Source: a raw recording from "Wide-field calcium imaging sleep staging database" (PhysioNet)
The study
A collection of wide-field GCaMP recordings from 12 mice at 16.81 Hz, divided into 10 s epochs that the authors scored as wake, NREM sleep, REM sleep or artefact. How the states were scored, and the exact mouse line, are not given here.

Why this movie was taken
It is one of many recordings made to pair cortical calcium activity with sleep state. This minute was picked to hold a change of state if there was one, not for anything seen in it, so it may be uneventful. The authors scored 0-30 s as REM sleep and 30-60 s as awake. The view is the whole dorsal cortex of a live mouse, front apparently up, in a single panel. Grey level shows the processed GCaMP signal: mid-grey is baseline, white +2.8%, black -2.8%; outside the brain is black. The whole-brain mean appears to have been removed, so shared slow waves are hidden and regions can look opposed. Single cells are not resolved. There are 504 frames over 60 s, each the mean of 2, enlarged 4-fold. Scale not recorded; no stimulus is mentioned.

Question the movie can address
Does the spatial pattern of cortical calcium signal differ between the scored states, and if so how, where and when?

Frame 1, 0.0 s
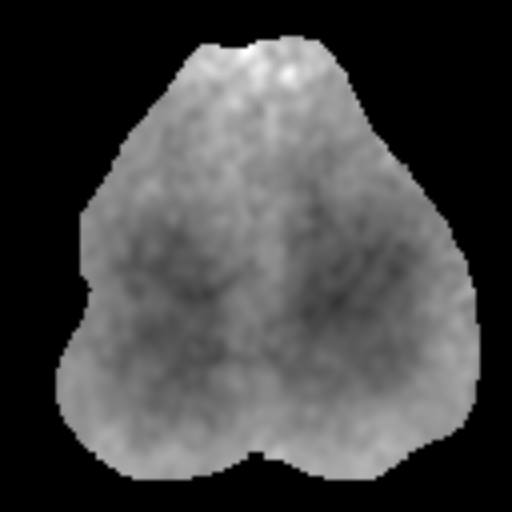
The dorsal cortex of a living mouse fills the view: frontal and motor areas toward the nose, somatosensory cortex at mid-length on each side, retrosplenial cortex along the rear midline, and visual cortex at the back. GCaMP fluoresces more when calcium enters active neurons, so each point pools the spiking and synaptic input of many cells and their processes, probably mostly in upper layers. Thalamic input, callosal and long-range cortical connections and brainstem and basal forebrain modulators shape this activity. In REM sleep, acetylcholine is known to be high while noradrenaline and serotonin are nearly silent and muscles lose tone; on waking, the monoamines return and movement and sensation re-engage the cortex. The recording asks whether that switch, scored at 30 s, redistributes cortical activity.

The authors score the mouse as in REM now. Calcium is highest at the frontal pole and lowest in two broad, roughly mirrored territories over mid-to-posterior cortex, probably somatosensory and parietal, while the midline and posterior rim sit nearer baseline. That symmetry suggests the hemispheres are coordinated. Because the brain-wide mean appears removed, the low areas are only less active than the rest, not necessarily silent, and one frame cannot identify REM; residual blood signal could also contribute.

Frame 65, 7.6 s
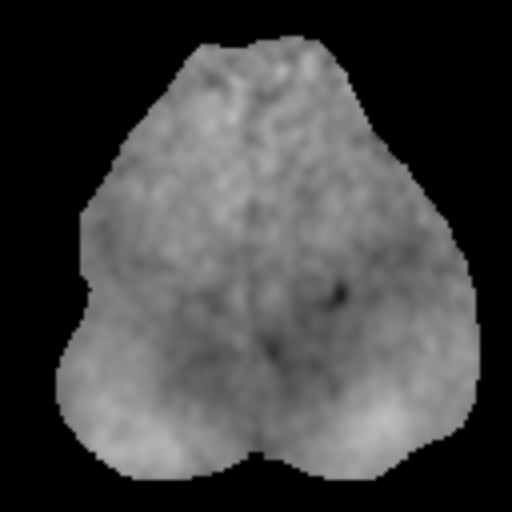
Still within scored REM, the cortex shifts its balance of activity over several seconds, so this state is not holding one fixed map. The frontal pole's excess calcium fades by about 4 s on one side and more slowly on the other. Visual cortex, already above baseline in one hemisphere at the start, climbs gradually on both sides. Lateral somatosensory cortex loses its low by 3.5 s, while medial motor cortex keeps a modest excess of about 0.5-0.9% to near 7 s. The relative low contracts toward medial parietal and retrosplenial cortex, where the midline, earlier spared, is now included. The matched change across hemispheres suggests shared drive, probably thalamic or cholinergic input plus callosal coupling. Internally generated visual activity is plausible in REM, but these frames cannot show its source.

In other mice, retrosplenial cortex was the most active dorsal region in REM (PMC9653484); here it is relatively low, though mean removal prevents an absolute reading. The compact parietal low that stays in place from 5 s, and the transient dark midline, look more like vessels than neurons, so changing blood volume may contribute to these slow shifts.

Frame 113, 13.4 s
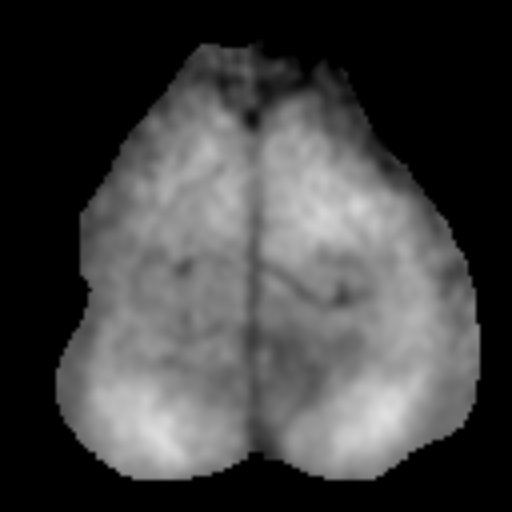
Visual cortex becomes the most steadily active territory in this stretch of scored REM, its calcium climbing on both sides to about 1.5% by 9 s and staying high. Two roughly mirrored somatosensory patches sit low from about 9.5 s and largely recover by 13.4 s, so sensory areas are not moving together. Shared thalamic or cholinergic drive with callosal coupling probably keeps the hemispheres matched.

The last second is much faster: motor and anterior somatosensory cortex rise, more strongly in one hemisphere, while the frontal pole, already below baseline from 9 s, and the lateral rims fall sharply. A brief phasic REM activation, perhaps with a twitch, is one guess. The midline and a branching vessel darken along with the rims, so a broad cortical rise could be making weakly responding regions look negative after mean removal; blood volume or brain movement could also contribute. The vessel ends at the fixed parietal low, supporting its vascular reading. A second compact low appears in the opposite hemisphere's somatosensory patch from about 10 s and outlasts the patch itself, so it too is probably local and vascular. Medial parietal and retrosplenial cortex stays relatively low mainly on one side.

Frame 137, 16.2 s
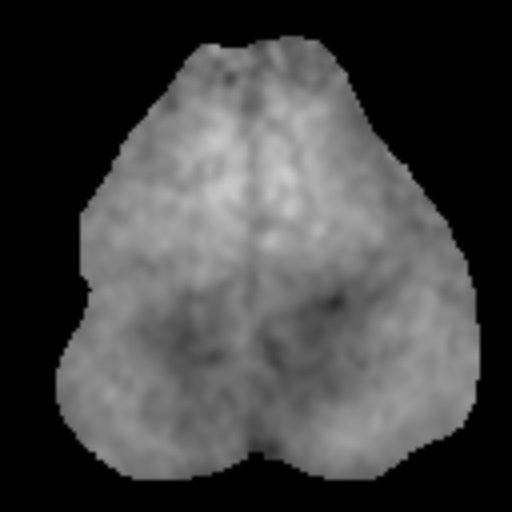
The burst of cortical activity that began before 13.4 s peaks near 13.8 s and ends within about two seconds, but only part of it leaves: visual cortex and the lateral band subside while medial motor cortex keeps climbing. Motor, anterior somatosensory and visual cortex are high to about 14.3 s, with the lateral band joining them in one hemisphere. Visual activity then falls steadily on both sides to 16.2 s, and the lateral band has largely gone by 15.3 s. The frontal pole, lateral rims and midline recover over the same period, which supports the view that they looked low largely because a broad rise elsewhere shifted the removed mean. This duration makes a single twitch less likely; a phasic REM episode or brief arousal remains a guess.

From 15.4 s, activity reorganises front to back: medial motor cortex reaches about 1.2% on both sides, while parietal and neighbouring medial posterior cortex falls bilaterally. Falling local drive could explain this, as could delayed blood-volume change. The vessel fades but the compact parietal low persists, so the two need not share one cause; its counterpart in the other hemisphere fades by 16.2 s.

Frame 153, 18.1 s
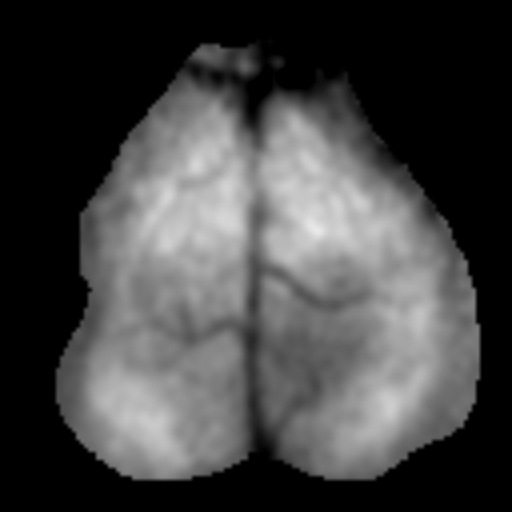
The cortex enters a second burst within scored REM, about 4.5 s after the first. Before it, medial motor cortex loses part of its excess without reaching baseline, parietal and medial posterior cortex reaches its lowest point near 16.8 s, and the frontal pole rises briefly above baseline. Visual cortex climbs first on both sides, from about 17.3 s, then motor and anterior somatosensory cortex brighten sharply by 18.1 s. A lateral band again links them in one hemisphere, where parietal-retrosplenial cortex stays low.

This recurring pattern suggests a repeated network event, perhaps a phasic REM surge or brief arousal from shared brainstem or thalamic drive. Its subsecond rise fits neuronal calcium better than slow blood-volume change alone. The midline sinus and its tributary veins darken together, as expected if vessels, lacking GCaMP, fall below a rising brain-wide mean. The frontal pole falls much further, mainly on one side, so movement or blood may add there. The compact parietal low faded by 17.2 s and a vessel now crosses its site, so it was not persistent.

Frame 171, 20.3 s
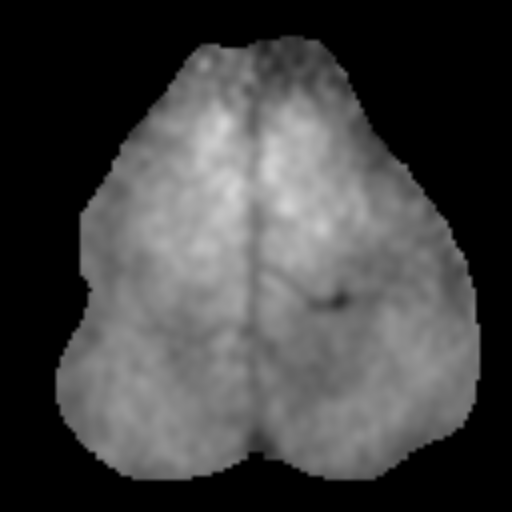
The second burst winds down over about two seconds, again within scored REM, and leaves medial motor cortex as the most active territory. Visual cortex subsides first, losing most of its excess by 19.5 s in one hemisphere and about half a second later in the other, and the lateral band linking it to anterior cortex weakens alongside. Medial motor cortex meanwhile rises, from about 1.1% at 18.5 s to 1.5% near 19.5 s, and stays bilateral at 20.3 s while anterior somatosensory activity to its side recedes slightly. Slow GCaMP decay could lengthen the tail, but would not by itself explain why motor cortex gains as visual cortex fades; sustained thalamic or recurrent frontal drive is a guess.

The first burst ended in the same order, which strengthens the case for a repeated network event. This time parietal cortex has not fallen into a comparable bilateral trough.

The midline sinus, veins and frontal pole recover as the burst fades, consistent with mean removal. The compact parietal low, however, returns from about 18.8 s and deepens on the vessel's course, so it is intermittent and probably a local vascular signal.

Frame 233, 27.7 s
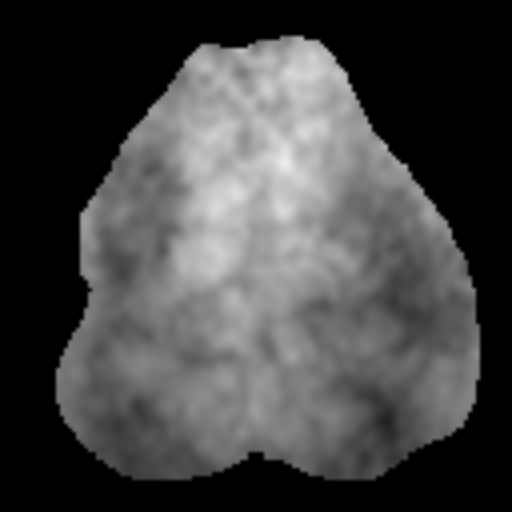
Medial motor and anterior somatosensory cortex stay jointly active for about six more seconds of scored REM, then the cortical pattern breaks up abruptly. Medial motor cortex holds near 1.5% on both sides to 26.5 s, while anterior somatosensory cortex gains further in one hemisphere, to about 2% by 25 s. Visual cortex regains a modest excess around 23-25 s mainly on one side. Parietal cortex rises slowly on both sides from about 22 s, and retrosplenial cortex less, so posteromedial gain begins well before the break. The second burst therefore passed into sustained anterior activity, which argues against a brief phasic surge as the whole explanation.

Between 26.5 and 27.7 s lateral somatosensory and posterior visual cortex fall on both sides, medial motor cortex stays high, and the frontal pole swings from very low to high. The midline sinus and veins lose their dark contrast as the rims recover, suggesting either that shared cortical calcium has dropped and lowered the removed mean, or that blood in these vessels has changed. Loss of common thalamic or cholinergic drive, or an early arousal, could do this. The 10 s scoring cannot exclude waking before 30 s, but movement may also contribute.

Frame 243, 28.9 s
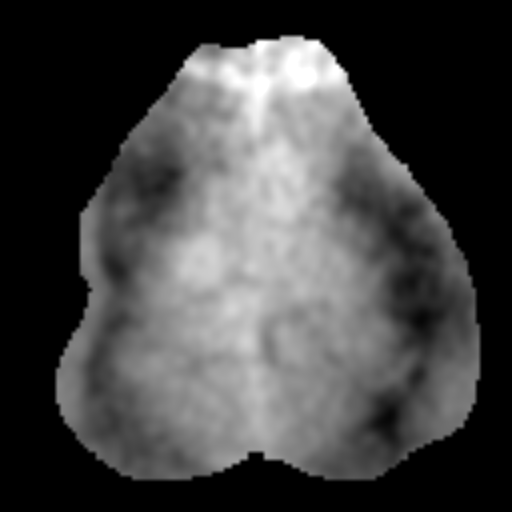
The cortex carries the break-up further over this last second of scored REM: lateral somatosensory cortex sinks on both sides into long, curved lows, to about -2% in one hemisphere, where a separate low persists in posterolateral visual cortex. The lows deepen progressively from 28.0 s. Medial motor cortex loses nearly half its excess in one hemisphere but keeps it in the other, while parietal, retrosplenial and medial visual cortex rise, parietal cortex to about 1%, replacing the front-to-back contrast with a medial-to-lateral one. One small somatosensory patch, perhaps a limb area, stays high on one side only.

The midline sinus now stands brighter than its surroundings along much of its length, the reverse of its appearance during the bursts. A fall in shared cortical calcium would do this after mean removal, with lateral sensory areas falling most. Less blood in the sinus would also do it, and blood in large draining veins is known to drop as mice begin to run (PMC11931294). Withdrawal of thalamic or cholinergic drive near waking is a guess. The frontal pole reaches the top of the range by 28.0-28.3 s and by 28.9 s joins a bright wedge along the anterior sinus, so vascular change or movement probably contributes there; waking itself cannot be identified from this map.

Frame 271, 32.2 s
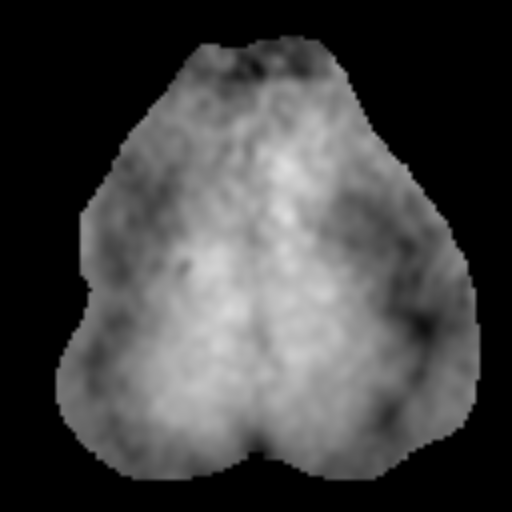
The cortex crosses the scored REM-to-wake boundary at 30 s without an abrupt change of map: the medial-to-lateral contrast that began before 29 s simply continues. Parietal, retrosplenial and medial visual cortex rise on both sides by about 30.5 s, reversing retrosplenial cortex's relative low earlier in REM, and the small somatosensory patch blends into this territory. Medial motor cortex stays active, more strongly in one hemisphere. Lateral somatosensory cortex is lowest around 29.0-29.9 s, then partly recovers by 32.2 s, least in one posterolateral strip.

This gradual shift fits a transition already under way before the 10 s scoring boundary, perhaps as monoamines return, but the map cannot confirm waking. The lateral recovery could reflect returning sensory drive.

The midline sinus goes from bright to slightly dark by 32.2 s, as rising shared cortical calcium or refilling with blood would produce. The frontal pole falls from very high to below baseline, mostly by 30.5 s, paralleling the sinus and again pointing to mean removal or a vascular contribution. A compact low reappears from about 31.3 s beside the anterior edge of the active territory, at the site where one sat during the first burst, so this probably vascular signal is not confined to scored REM.

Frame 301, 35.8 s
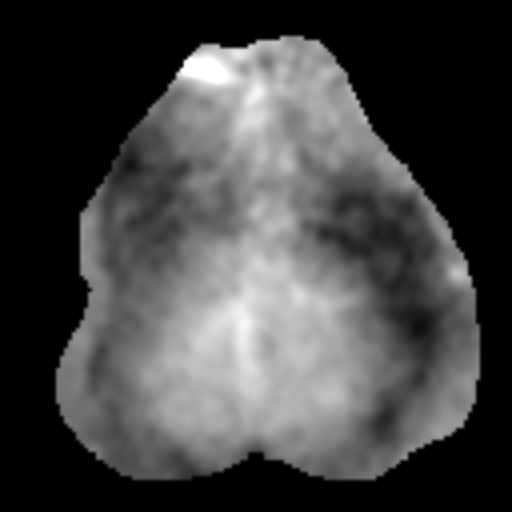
In these first seconds of scored wake, the cortex holds one map for about three seconds. Parietal, retrosplenial and medial visual cortex stay high on both sides to 35.2 s, while lateral somatosensory cortex stays relatively low. Medial motor cortex gradually loses its excess, leaving posteromedial cortex dominant. These posterior areas are strongly interconnected, so a shared network state resembling quiet wakefulness is possible, but the map does not establish it.

Between 35.2 and 35.8 s sensorimotor cortex falls sharply on both sides. The steepest losses are in motor and probable limb areas flanking the midline, and they join the existing lateral somatosensory low, which deepens less and mainly in one hemisphere. The frontal pole simultaneously swings from low to saturated on one side, and the posterior midline brightens, much as around 28 s, although that earlier fall was mainly lateral. A drop in shared cortical calcium could recur here, or a change in sinus blood, so this vessel and frontal pattern is not unique to scored REM. Movement may contribute, especially at the frontal pole. The compact low seen at 32.2 s disappears during the same half second.

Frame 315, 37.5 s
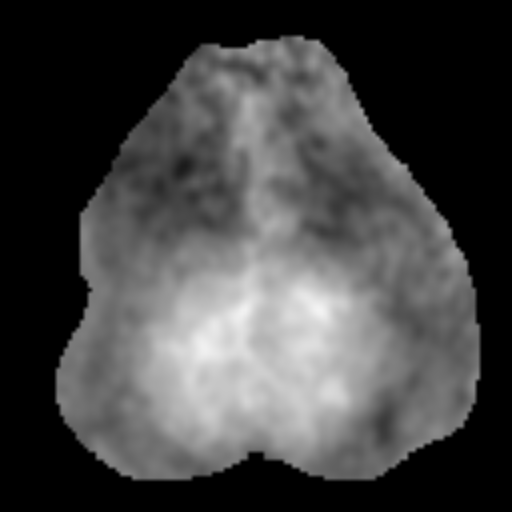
The cortex now sorts into a front-to-back pattern, with posteromedial areas active and motor cortex relatively quiet, nearly the reverse of the sustained motor excess late in scored REM. Parietal, retrosplenial and medial visual cortex climb on both sides, most clearly from 36.9 s, with brighter patches in each hemisphere by 37.5 s. Motor and anterior somatosensory cortex become or stay low bilaterally, while the lateral somatosensory low eases after 36.4 s in the hemisphere where it was deeper; the posterolateral visual strip persists. Quiet wakefulness with strong posterior network coupling is one guess, but mean removal leaves open whether posterior cortex rose or anterior cortex fell.

The frontal pole's signal spreads across both sides by 36.4 s, shifts sides by 36.9 s and disappears by 37.5 s. The midline sinus stays brighter than adjacent motor cortex after that collapse, so mean removal alone cannot explain the frontal swings, and movement or blood is more likely there.

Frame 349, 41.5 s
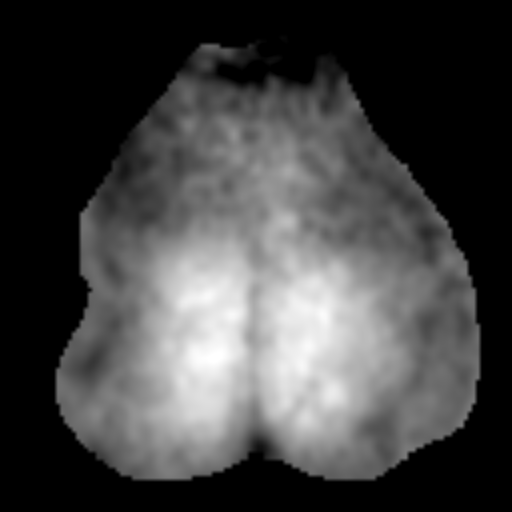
The cortex keeps its posteromedial territory dominant through about four more seconds of scored wake, then strengthens it, so this is a sustained network state and not a brief burst. Parietal, retrosplenial and medial visual cortex dip slightly to 38.8 s, then climb on both sides from 39.5 s, parietal cortex reaching about 2.3% by 41.5 s. Medial motor cortex meanwhile recovers toward baseline, first in one hemisphere and by 41.5 s in both, leaving the anterior low mainly lateral. Posterior activity therefore does not require a matching motor low. Recurrent coupling among posterior areas during quiet wakefulness is a guess; no behaviour is available to test it.

From 40.8 s the posterior midline sinus darkens between the two active territories. Because posterior cortex and sinus move in opposite directions, a shift in the removed mean cannot explain the posterior gain; whether shared calcium or blood in the sinus moved the sinus itself is open. The frontal pole falls by 38.2 s, well before the sinus, so blood or movement probably contributes there, before its deepest low at 41.5 s.

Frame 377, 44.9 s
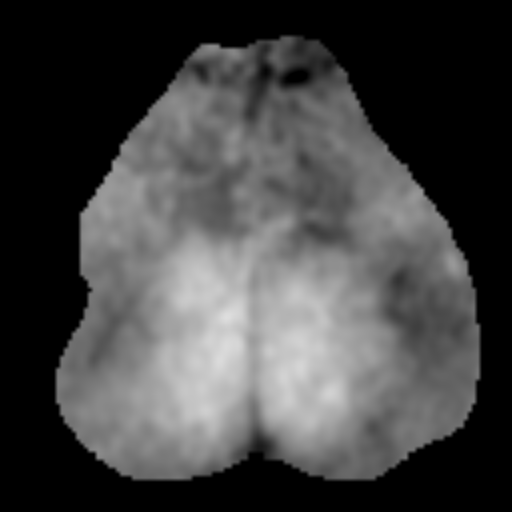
Posteromedial cortex passes its peak and slowly loses activity, while anterior cortex rearranges. Parietal, retrosplenial and medial visual cortex stay bright on both sides to about 43.2 s, then dim gradually but remain dominant at 44.9 s, so this scored-wake network state has now lasted well over five seconds.

The anterior low moves from lateral to medial. Lateral anterior cortex, probably face and mouth sensorimotor areas, recovers by 44.9 s to around or slightly above baseline on both sides. Motor cortex nearer the midline sinks, from about 43.2 s in one hemisphere and clearly in both by 44.9 s. Because motor and posteromedial cortex decline together while lateral cortex rises, a simple front-back seesaw or a uniform mean shift cannot explain the pattern. Changing thalamic or orofacial drive is a guess.

Lateral somatosensory cortex falls again from 44.3 s, mainly in one hemisphere. The frontal pole partly recovers from 43.2 s, but its patchy lows still suggest blood or movement.

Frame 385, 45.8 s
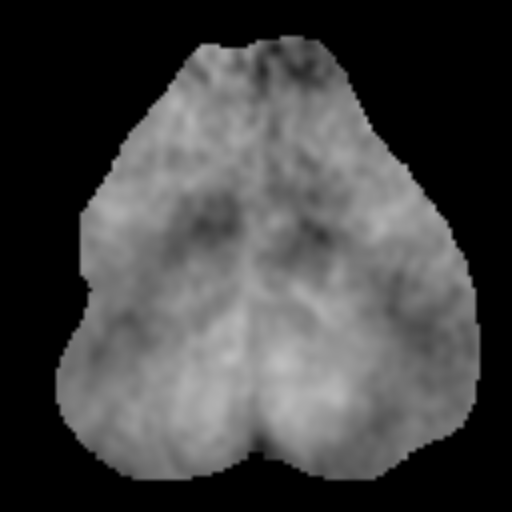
The posteromedial network now withdraws quickly after its slow decline, retreating from front to back. Parietal cortex and the adjoining medial somatosensory cortex hold until about 45.3 s, then lose most of their excess calcium by 45.7 s, earlier and further in one hemisphere. Retrosplenial and medial visual cortex dim too but stay modestly high on both sides. A subsecond fall fits reduced spiking and GCaMP decay better than blood volume alone; weakening recurrent or thalamic drive to the parietal end of the network is a guess.

The paired low in medial motor cortex tightens and moves back into this vacated ground, probably near the limb areas, while more anterior motor cortex recovers to around or slightly above baseline. Mean removal could lift anterior cortex as posterior activity falls, but it cannot explain why the paired patches deepen. This all happens within scored wake, so the cortical map reorganises without a scored change of state.

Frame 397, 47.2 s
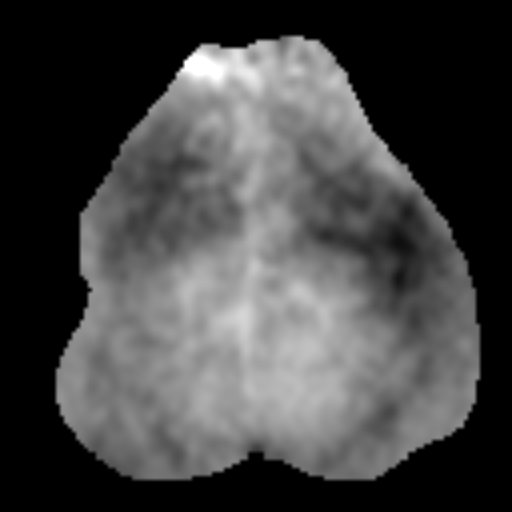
Lateral anterior cortex, probably forelimb, face and mouth sensorimotor areas, loses activity on both sides in about a second, within scored wake. The earlier paired lows near the limb areas largely fade by 46.3 s. A broader low then emerges from 46.5 s and deepens steeply by 47.0-47.2 s, much more in one hemisphere. Parietal cortex brightens again by 46.0-46.5 s, so its withdrawal at 45.8 s was a brief dip, while retrosplenial and medial visual cortex keep falling to about 46.6 s and only then begin to turn. The posteromedial areas therefore do not move as one block.

The posterior midline sinus stays dark to 46.8 s, then lightens as the low deepens, while the frontal pole flips from very low to saturated on one side by 47.0 s. Much the same combination occurred near 28 s and 35.8 s, so this looks like a recurrent event spanning both scored states. A drop in shared cortical calcium, with lateral sensorimotor areas falling most through lost thalamic or orofacial drive, is one guess. The curved, vessel-like streaks inside the low and the frontal flip suggest that blood or movement contributes.

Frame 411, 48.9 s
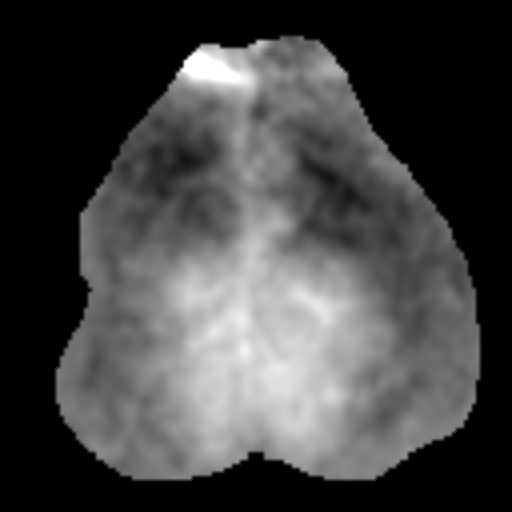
The drop in lateral sensorimotor activity bottoms out and begins to reverse, while posteromedial cortex regains dominance, all within scored wake. The low deepens on both sides through about 47.8-48.3 s, remaining much stronger in one hemisphere. Its lateral somatosensory part then recovers by 48.9 s, leaving paired lows nearer the midline in motor and anterior somatosensory cortex. Parietal, retrosplenial and medial visual cortex brighten progressively, most clearly from 48.3 s, restoring the earlier front-to-back pattern. Returning sensory drive laterally and renewed recurrent coupling posteriorly are guesses.

The midline sinus and its tributary veins stand out bright by 47.8-48.1 s. A fall in shared cortical calcium would do this after mean removal; so would less blood in these veins, as large draining veins show when mice begin to run (PMC11931294). By 48.9 s the sinus has dimmed anteriorly while posterior cortex beside it has risen to nearly match it, so the posterior gain is probably real rather than an effect of mean removal. The frontal pole saturates on both sides from 47.5 s, then collapses on one side between 48.7 and 48.9 s; so abrupt and one-sided a loss points to movement or blood.

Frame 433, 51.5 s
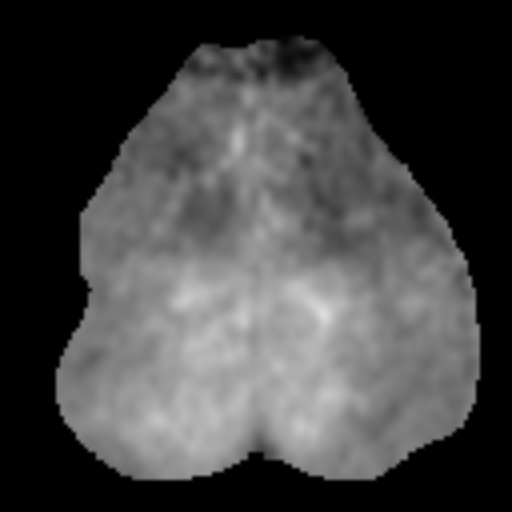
The cortex evens out: the front-to-back contrast of this scored-wake period weakens without reversing. Motor and anterior somatosensory cortex recover first in one hemisphere, mostly by 50.2 s. The other stays low to 51.1 s, with a lateral somatosensory strip deepening around 50.2-50.7 s before it too eases. This staggered recovery argues against a uniform mean shift and suggests locally returning thalamic or sensorimotor drive, though that is a guess. A compact medial low, probably near a limb area, remains on one side.

Parietal, retrosplenial and medial visual cortex stay dominant but lose part of their excess, mostly after 50.7 s, while more lateral visual and somatosensory cortex rises toward or above baseline. The posterior sinus changes from bright to slightly dark by 51.5 s. If that reflects rising shared calcium, mean removal could account for some of the posteromedial decline, but more blood in the sinus would look the same. A curved parietal streak stays bright as the sinus darkens; its vessel-like shape makes blood a possible contributor. The frontal pole loses its saturation by 49.7 s and is very low by 51.5 s, again following the sinus's direction.

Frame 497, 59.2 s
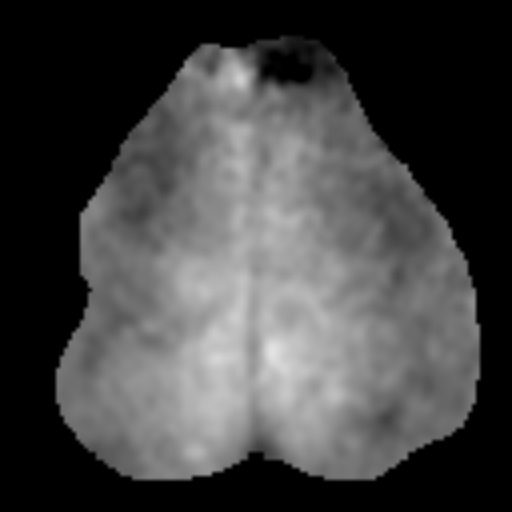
Posteromedial cortex keeps its lead, so the evening-out at 51.5 s was only a pause in this scored-wake network state. From 52.8 to 55.3 s the excess broadens into lateral visual and posterior somatosensory cortex, then concentrates in parietal, retrosplenial and medial visual cortex by 56.7 s. Lateral anterior cortex, probably face, mouth and forelimb sensorimotor areas, sinks on both sides, most deeply around 55.3 s. Strong posterior coupling with reduced orofacial drive is a guess.

By 57.9 s parietal and adjoining sensorimotor cortex dim on both sides and lateral somatosensory cortex falls mainly in one hemisphere, while retrosplenial cortex brightens. The midline sinus and its veins turn bright together, a weaker version of the events near 28, 35.8 and 47.2 s, with the same choice between shared calcium and venous blood. At 59.2 s the sinus is dark again while medial motor cortex has risen bilaterally to about 0.5%, joining retrosplenial cortex in a medial band. That is only about a third of its late-REM level, but it shows that medial motor activity is not confined to scored REM. The frontal pole's opposite extremes on its two sides favour movement or blood there.

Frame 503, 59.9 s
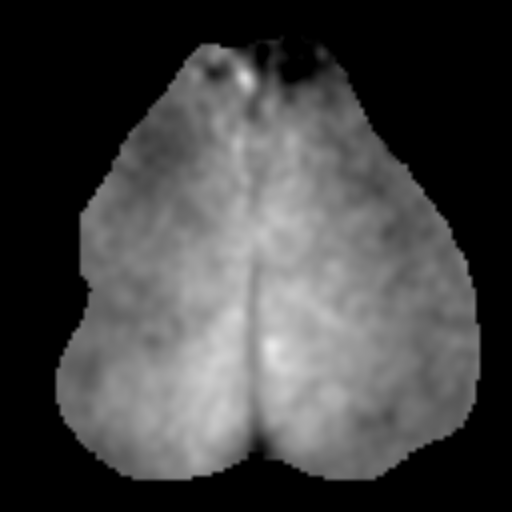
The cortex ends the minute holding its medial band: medial motor cortex stays about 0.4-0.5% above the brain-wide mean on both sides through this last 0.7 s of scored wake, while parietal, retrosplenial and medial visual cortex remain the stronger part. The posterior sinus stays dark between the active territories, so the bright-sinus event near 57.9 s has not recurred. Lateral anterior cortex, probably orofacial and forelimb sensorimotor areas, eases toward baseline in one hemisphere but remains low in the other. That change is small and may be only ongoing fluctuation. The frontal pole keeps its opposite extremes, still more like movement or blood than neuronal activity.

Over the minute, anterior cortex dominated late in scored REM and posteromedial cortex for most of scored wake. The shift began before 29 s and passed gradually through 30 s, while events combining a bright sinus, a bright frontal pole and low sensorimotor cortex appeared in both states. The maps therefore differ in tendency, but one transition, with the brain-wide mean apparently removed, cannot show that sleep state caused the difference.

